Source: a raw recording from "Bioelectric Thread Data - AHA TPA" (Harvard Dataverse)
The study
Bioelectric threads are fibrin threads seeded with human iPSC-derived cardiomyocytes (WTC-GCaMP6f line), meant to carry excitation between pieces of heart tissue. One isolated, perfused healthy rat heart received three such sutures in turn, to test delivery by stitching; repeated trials are not independent samples.

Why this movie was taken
It is an unpaced trial with suture 3 in the left ventricle, view logged as "OtherSide"; the trigger channel shows no stimuli. Other suture 3 trials were paced. Left: raw fluorescence (inferred green camera, gamma 0.7). Right: dF/F, 0-10%, square-root scale, black-purple-orange-pale yellow, against a running 4 s resting baseline, lightly smoothed, damped in dim areas. The channel mixes GCaMP6f calcium (human cells only) with weak rat-heart di-4-ANEPPS voltage signal (1-2%, brightening on depolarisation). It covers 0-16.38 s as 546 frames of 30 ms, each averaged from 1 ms frames. About 33 µm per pixel before 3x enlargement. Motion is uncorrected, so flicker at edges and texture may be movement, and glow beside tissue scattered light. Use of a contraction blocker is not recorded. No label identifies structures in the frames.

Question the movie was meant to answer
Without pacing, does fluorescence change over time in this view of the sutured heart, and if so where and with what timing?

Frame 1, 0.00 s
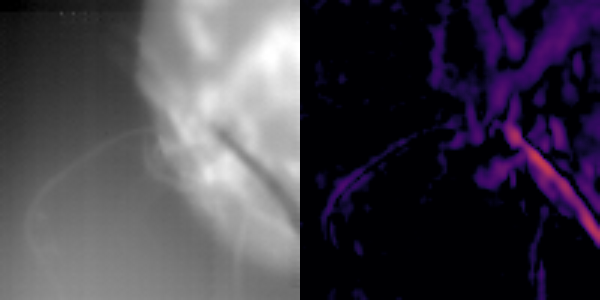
A Langendorff-perfused rat heart is kept alive by oxygenated solution driven through its coronary arteries. Left unpaced, such a heart is normally driven by its sinus node: depolarisation spreads through the conduction system and gap junctions, calcium enters and is released in each myocyte, and the muscle shortens, typically several times per second. The suture adds a second excitable tissue, human cardiomyocytes in fibrin, which often fire on their own, more slowly. With no stimuli, this trial asks whether either tissue changes rhythmically, and whether any thread calcium signal keeps its own time or follows the heart. Following would suggest coupling, but would not prove it, because the beating muscle also drags the thread.

At this instant the muscle is probably displaced from its resting position. The strongest rise hugs one flank of a dark, straight structure crossing the tissue, with almost none on the other flank, as expected if a high-contrast edge shifted. That structure could be a vessel, lead or suture. The thin filament looping into the bath, possibly suture, is also outlined only faintly along its edges. Weaker bands across the myocardium could include depolarisation, but their patchiness fits moving texture as well. One frame cannot establish a beat, or human-cell calcium release.

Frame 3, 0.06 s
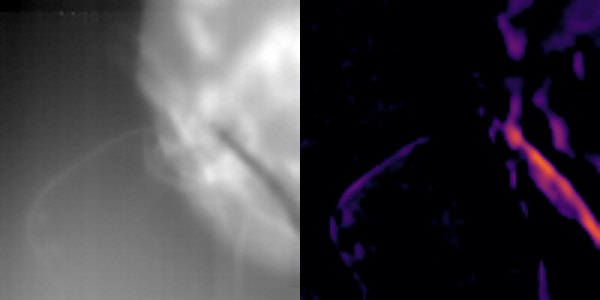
The heart is moving away from the bath, and that movement accounts for what changes. Over about 60 ms the whole visible muscle shifts inward by roughly 8 µm: the broad weak bands across the myocardium fade as their edges return toward baseline position, the rise along one flank of the dark structure strengthens, and the filament's paired outline becomes mostly a single edge.

Rat ventricular action potentials are known to be short, lasting tens of milliseconds, so fading bands could in principle be repolarisation reported by di-4-ANEPPS. That reading is weak here. The bands follow the tissue's texture instead of filling it, and no muscle-wide dimming is left once the displacement is allowed for. The movement could be shortening, but it could equally be the heart rocking on its cannula, since margin, dark structure and filament all shift the same way.

Human-cell calcium is also a poor explanation for the fading: it spans muscle, and GCaMP6f transients in iPSC-derived cardiomyocytes usually decay over hundreds of milliseconds. The filament's one-sided outline still favours movement.

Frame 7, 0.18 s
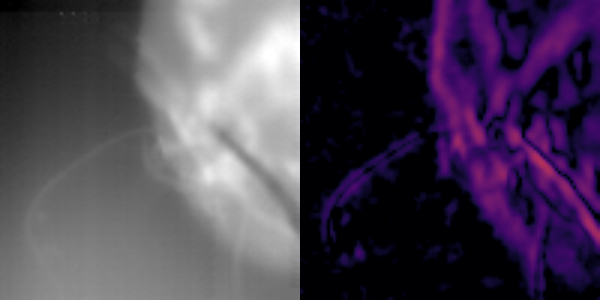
The heart swings back toward the bath here, and no electrical activation is needed to explain the change. It stays near its inward limit until about 0.12 s and has moved outward by roughly 13 µm at 0.18 s. Fluorescence rises along the free margin because bright muscle now covers what had been darker bath, and bands appear across the myocardium as its texture shifts.

Depolarisation should look different. Gap junctions would carry activation across this field within milliseconds, so di-4-ANEPPS would fill the muscle within a single 30 ms frame and fade as the short rat action potential ended. Here the rise climbs steadily over about 60 ms in step with displacement, and no muscle-wide brightening stands apart from it.

As the margin brightens, the rise along the dark structure weakens, a line of no rise opens beside it, and the filament's outline becomes paired again, all as expected if the same edges pass through their baseline position. Outward movement would fit a relaxing, filling ventricle, but also a passive rebound. No separate human-cell calcium transient is identifiable, and one swing gives no rate.

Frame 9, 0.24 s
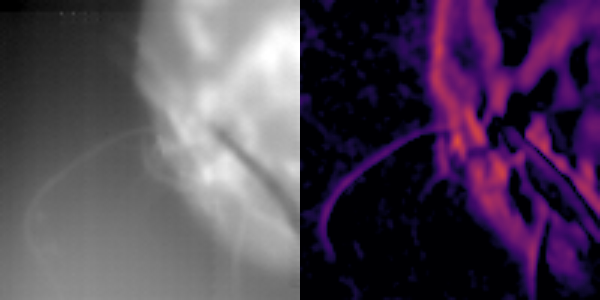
The heart is still moving outward, and displacement makes nearly all of the signal. Over 60 ms the muscle shifts about another 10 µm toward the bath: the rise strengthens along the free margin and where the filament meets the heart, while neighbouring myocardium falls to no rise. Along the dark structure, the rise fades on the bath-facing flank and grows in patches on the opposite one, as expected if tissue has crossed its baseline position.

The strongest patches reach about 3%, above the 1-2% expected of di-4-ANEPPS here, and have climbed since about 0.12 s, long for a rat action potential. An outward-moving margin is more natural for a ventricle that is relaxing and filling than for one that is shortening, though the whole visible heart moves together, so rocking by the perfusion or the bath could do the same.

The filament's paired outline merges into one continuous line reaching the heart. If it carries human cardiomyocytes, GCaMP6f calcium could contribute, but it changes together with the muscle, so traction is simpler. A decay outlasting the muscle's return would favour calcium.

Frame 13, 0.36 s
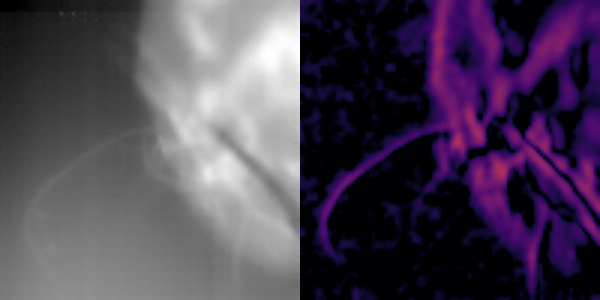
The heart muscle fires here, while it lies at the outward limit of its swing. The margin-raised posture is held from about 0.24 to 0.30 s; at 0.30 s a weak brightening, about 0.4% on average, fills the muscle within one frame, including patches that showed no rise before, while the edges stay put and the bath hardly changes. It has largely gone by 0.33 s. That suddenness, spread and brevity are what di-4-ANEPPS should report when gap junctions carry a short rat action potential across the field.

The muscle then leaves its outward position. By 0.36 s the rise has weakened along the free margin and beside the filament's junction, and strengthened on the bath-facing flank of the dark structure. An inward movement starting within 30-60 ms of activation fits excitation-contraction coupling: calcium enters, triggers release from the sarcoplasmic reticulum, and cross-bridges form. One sequence cannot show that the two are linked, because the heart could be swinging for other reasons.

The filament dims only slightly and stays one line. A small mechanical lag behind the muscle explains this as well as slow GCaMP6f decay would.

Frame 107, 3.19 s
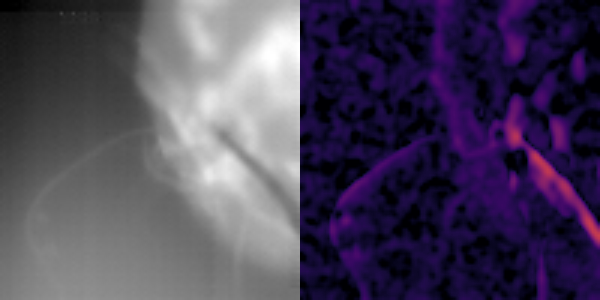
The heart is firing regularly, about every 0.33 s, whether or not it moves much. Brief muscle-wide brightenings have recurred without a gap from 0.30 to 3.01 s, near 180 per minute; isolated, spontaneously beating rat hearts have been recorded near 310 (PMC3953749), so this pacemaker is slow but steady. Its movement is less steady: from about 1.8 to 3.1 s the heart makes three shallow swings against four activations, so motion is not simply one contraction per beat.

At 3.01 s the order is the textbook one. The tissue holds its outward position through 2.95 s, a diffuse rise fills the myocardium while edges, filament and bath hardly change, and only then does the pattern collapse; by 3.13 s one flank of the dark structure dominates. Activation followed by shortening fits, as at 0.30 s.

A different tissue may also be active. A compact spot about 100 µm across, just inside the free margin and under a millimetre from the filament's junction, rises at about 2.3 s and falls at about 3.0 s, by about 1%, independently of posture. That is far too slow for a rat action potential and probably a GCaMP6f transient in human cells. The filament itself only shifts with the muscle.

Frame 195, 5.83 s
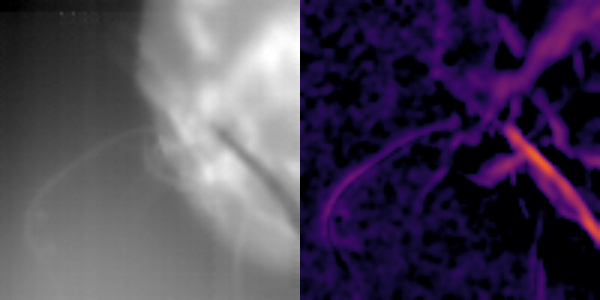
The heart keeps firing without pacing, and another activation falls at 5.68 s, as the muscle nears the outward end of a swing. The rise on one flank of the dark structure, with most myocardium at baseline, marks the inward posture at 5.53-5.59 s; the muscle then moves outward, and at 5.68 s a brief diffuse rise fills it before the margin-raised posture peaks near 5.74 s. By 5.83 s it has started a large inward swing, again the order expected of activation followed by shortening.

The swing lasts about 0.36 s, close to the electrical interval of 0.33-0.34 s, but just before this the heart swung more slowly, about every 0.4 s, while activation kept its pace. Part of the movement must therefore have another source. The heart's resting posture also begins a slow shift of about 10 µm at this time.

The compact spot inside the free margin rises again from about 5.2 to 5.9 s, some 2.9 s after its first rise, and stays raised as posture reverses. A recurring 0.7 s transient on its own clock strengthens the case for human GCaMP6f cells. The filament shows none of this: its signal switches edges with the heart and fades within about 60 ms.

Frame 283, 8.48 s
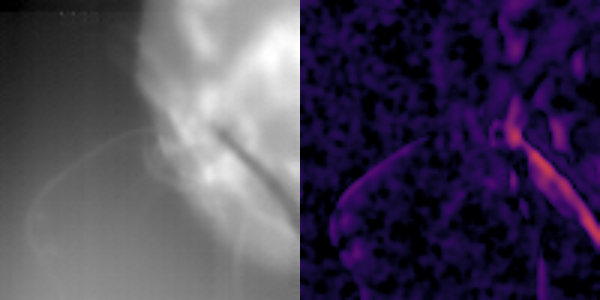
The heart fires at 8.36 s, on schedule but out of step with its own movement. The diffuse rise, about 0.4% averaged over the muscle and over 1% in its brightest lobe, hardly touches the bath, disappears by 8.42 s, and follows the previous activation, at 8.03 s, by the usual 0.33 s. That regularity, spread and brevity make a rat action potential reported by di-4-ANEPPS the likely cause, and argue against lamp flicker.

The free margin brightens from 8.11 s, holds at 8.17-8.24 s and is already retreating by 8.30 s, before the activation, so this inward movement cannot be the response to it. The swing lasts about 0.42 s, longer than the electrical cycle. At 0.30, 3.01 and 5.68 s activation met the muscle at or near its outward limit; here it comes well into the inward leg. Movement is therefore only partly tied to activation, and neither mechanical extreme can safely be called diastole.

The compact spot inside the free margin rises a third time from about 8.1 s, again 2.9 s after the last, and stands out against dark muscle at 8.42-8.48 s. It does not flinch at the activation, as expected of human GCaMP6f cells keeping their own time. The filament's outline still only switches edges with the muscle.

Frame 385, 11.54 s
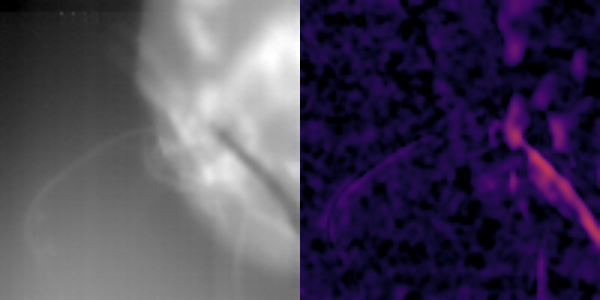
The heart keeps firing every 0.33-0.36 s, and the broad rise at 11.36 s is one of these activations. It fills the muscle in a single frame as the heart swings outward, so the free margin seems to brighten abruptly at that moment. The weak fluorescence at 11.48 s is different: it appears as edges dim on the inward leg, and tissue crossing its baseline position explains it without depolarisation.

The swing itself takes about 0.4 s, from the raised flank of the dark structure at 11.18 s nearly back to it at 11.54 s, again longer than the electrical interval. Around 9.9-10.5 s the swings almost vanished while activation continued without a gap. Weak movement therefore does not mean missed beats; a second movement at a slightly different rate, alternately adding to and cancelling the first, would give this waxing and waning.

The compact spot inside the free margin has risen a fourth time, from about 11.0 s, and is still raised at 11.54 s, when most muscle is dark. Its rises last about 0.7 s and come 2.9 s apart, probably human GCaMP6f calcium. The filament loses most of its outline between 11.48 and 11.54 s, too fast for GCaMP6f decay, and trails the muscle slightly, as a passive tether would.

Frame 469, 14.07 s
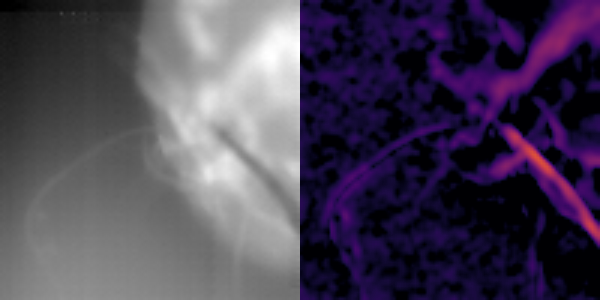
The heart fires at 13.68 and again at 14.01 s, its usual interval, so the mechanical stillness here is not an electrical pause. After the margin-raised state at 13.71 s the tissue moves inward by about 13.80 s and then almost stops, with one flank of the dark structure raised, until 14.07 s. At 14.01 s a diffuse rise spreads through the upper and lateral myocardium while edges and filament hardly shift, and it has almost gone by 14.07 s. Its brevity and timing fit rat di-4-ANEPPS depolarisation, and its absence from the bath argues against lamp flicker.

The held posture is not one of the usual two. From about 13.5 s the heart also shifts by roughly 10 µm across the direction of its swings, much as it did about 8.1 s earlier, near 5.6 s. Two such shifts suggest an outside influence such as the perfusion system as readily as the heart. Little inward movement follows the 14.01 s activation so far, so shortening was weak, delayed or cancelled by other motion.

The compact spot inside the free margin has been quiet since about 11.7 s and ignores the 14.01 s activation. The filament's outline becomes paired as the muscle moves, with no sign of a separate GCaMP6f transient, though dim areas are damped.

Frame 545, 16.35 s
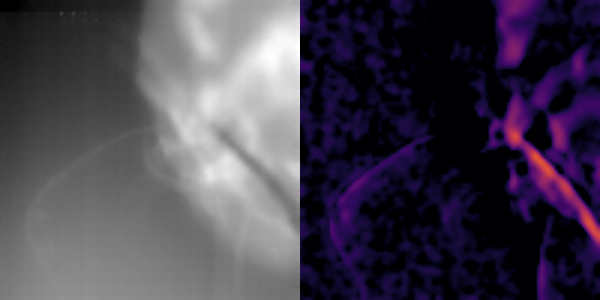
The heart is still firing on its own clock as the movie ends, with activations at 15.99 and 16.32 s. Both appear as brief muscle-wide rises, but they meet the muscle in new places: the first near its inward limit, with the flank of the dark structure raised, the second midway through an inward swing. Activation began the movie at the outward limit, so its relation to the movement has drifted. The muscle reaches the margin-raised state by about 16.2 s and is returning at 16.35 s, a swing of nearly 0.4 s. The weak fluorescence at 16.11 and 16.29 s is tissue passing its baseline position, not depolarisation.

The compact spot inside the free margin made a fifth rise, from about 14.3 to 15.0 s. Its rises come 2.9-3.3 s apart, near 20 per minute, against about 180 for the heart, and start at varying points in the heart's cycle. Rat muscle carries no calcium indicator here, so the likely source is a small group of human GCaMP6f cells firing alone and not captured by the heart.

The filament switches edges with the muscle within 60-90 ms, showing no separate GCaMP6f transient. Fluorescence thus changes rhythmically without pacing in three ways: motion, regular muscle activation and one slow local spot.

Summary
A perfused rat heart, left unpaced, fires steadily from 0 to 16.38 s, presumably from its own pacemaker. A brief muscle-wide brightening, about 0.4% and mostly one frame long, recurs every 0.33-0.36 s from 0.30 to 16.32 s, 49 times without a gap (about 180 per minute). It spares the bath and fits di-4-ANEPPS reporting short rat action potentials spread by gap junctions.

Displacement dominates the signal but keeps looser time. Margin, dark structure and muscle swing together, up to about 50 µm, between a margin-raised outward posture (0.24 s) and an inward posture with a flank of the dark structure raised (3.19, 11.54 s). Swings last about 0.3-0.5 s, nearly vanish around 1.9-3.1, 9.9-10.5 and 13.7-14.2 s, and drift relative to activation, so neither extreme can be called diastole. The filament follows the muscle about 20 ms late, as a passive tether would.

One compact spot, about 100 µm across, just inside the free margin, rises by about 1% for 0.7 s at 2.3, 5.2, 8.1, 11.0 and 14.3 s, probably human-cell calcium.

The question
Fluorescence does change without pacing, in three ways. Motion concentrates along the free margin, the filament's junction and the flanks of the dark structure. Electrical activation fills the muscle about every 0.33 s; 0.30, 3.01, 8.36, 11.36 and 14.01 s show it. The spot keeps a third rhythm, 2.9-3.3 s, unrelated to posture and not fixed to the heart's beat. Rat cells carry no calcium indicator here, so human GCaMP6f cells are the likely source, firing alone and uncaptured. That identity is inferred from place, duration and rhythm. Two other unpaced recordings of this view show the same spot, at 2.8-3.6 s, though they are not independent. Coupling between thread and heart is not shown, and nothing similar appears along the filament.

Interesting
1. The spot fires near 20 per minute, slower than the roughly 60 reported for human cardiomyocytes on fibrin microthreads (PMC6004416), and its rises last longer than the 0.37 s of this suture's strong calcium transients in a 0.5 Hz paced recording. A small, isolated cluster with slow pacemaking and calcium removal could explain both. Confidence is moderate; a slowly shifting bright speck is the main alternative. Histology for human cells, and pacing the heart while watching the spot, would test identity and coupling.

2. Activation is regular while movement is not. Only a minor part of the displacement keeps the 3 Hz beat; much of it lies nearer 2.5 Hz and drifts. Perfusion pulsation, the heart swinging on its cannula, or a chamber out of view beating at its own rate could add to contraction and cancel it at times. I am confident of the mismatch, unsure of the cause. ECG, ventricular pressure and a brief pump stop would separate these.

3. The heart shifts about 10 µm across its swings near 5.6 and 13.7 s, 8.1 s apart, and the same spacing recurs in the two other recordings. A slow cycle in the perfusion apparatus is the likely cause, and it accounts for the odd posture at 13.80-14.07 s better than an ectopic beat would. Confidence is moderate. Logging pump and perfusion pressure would test it.

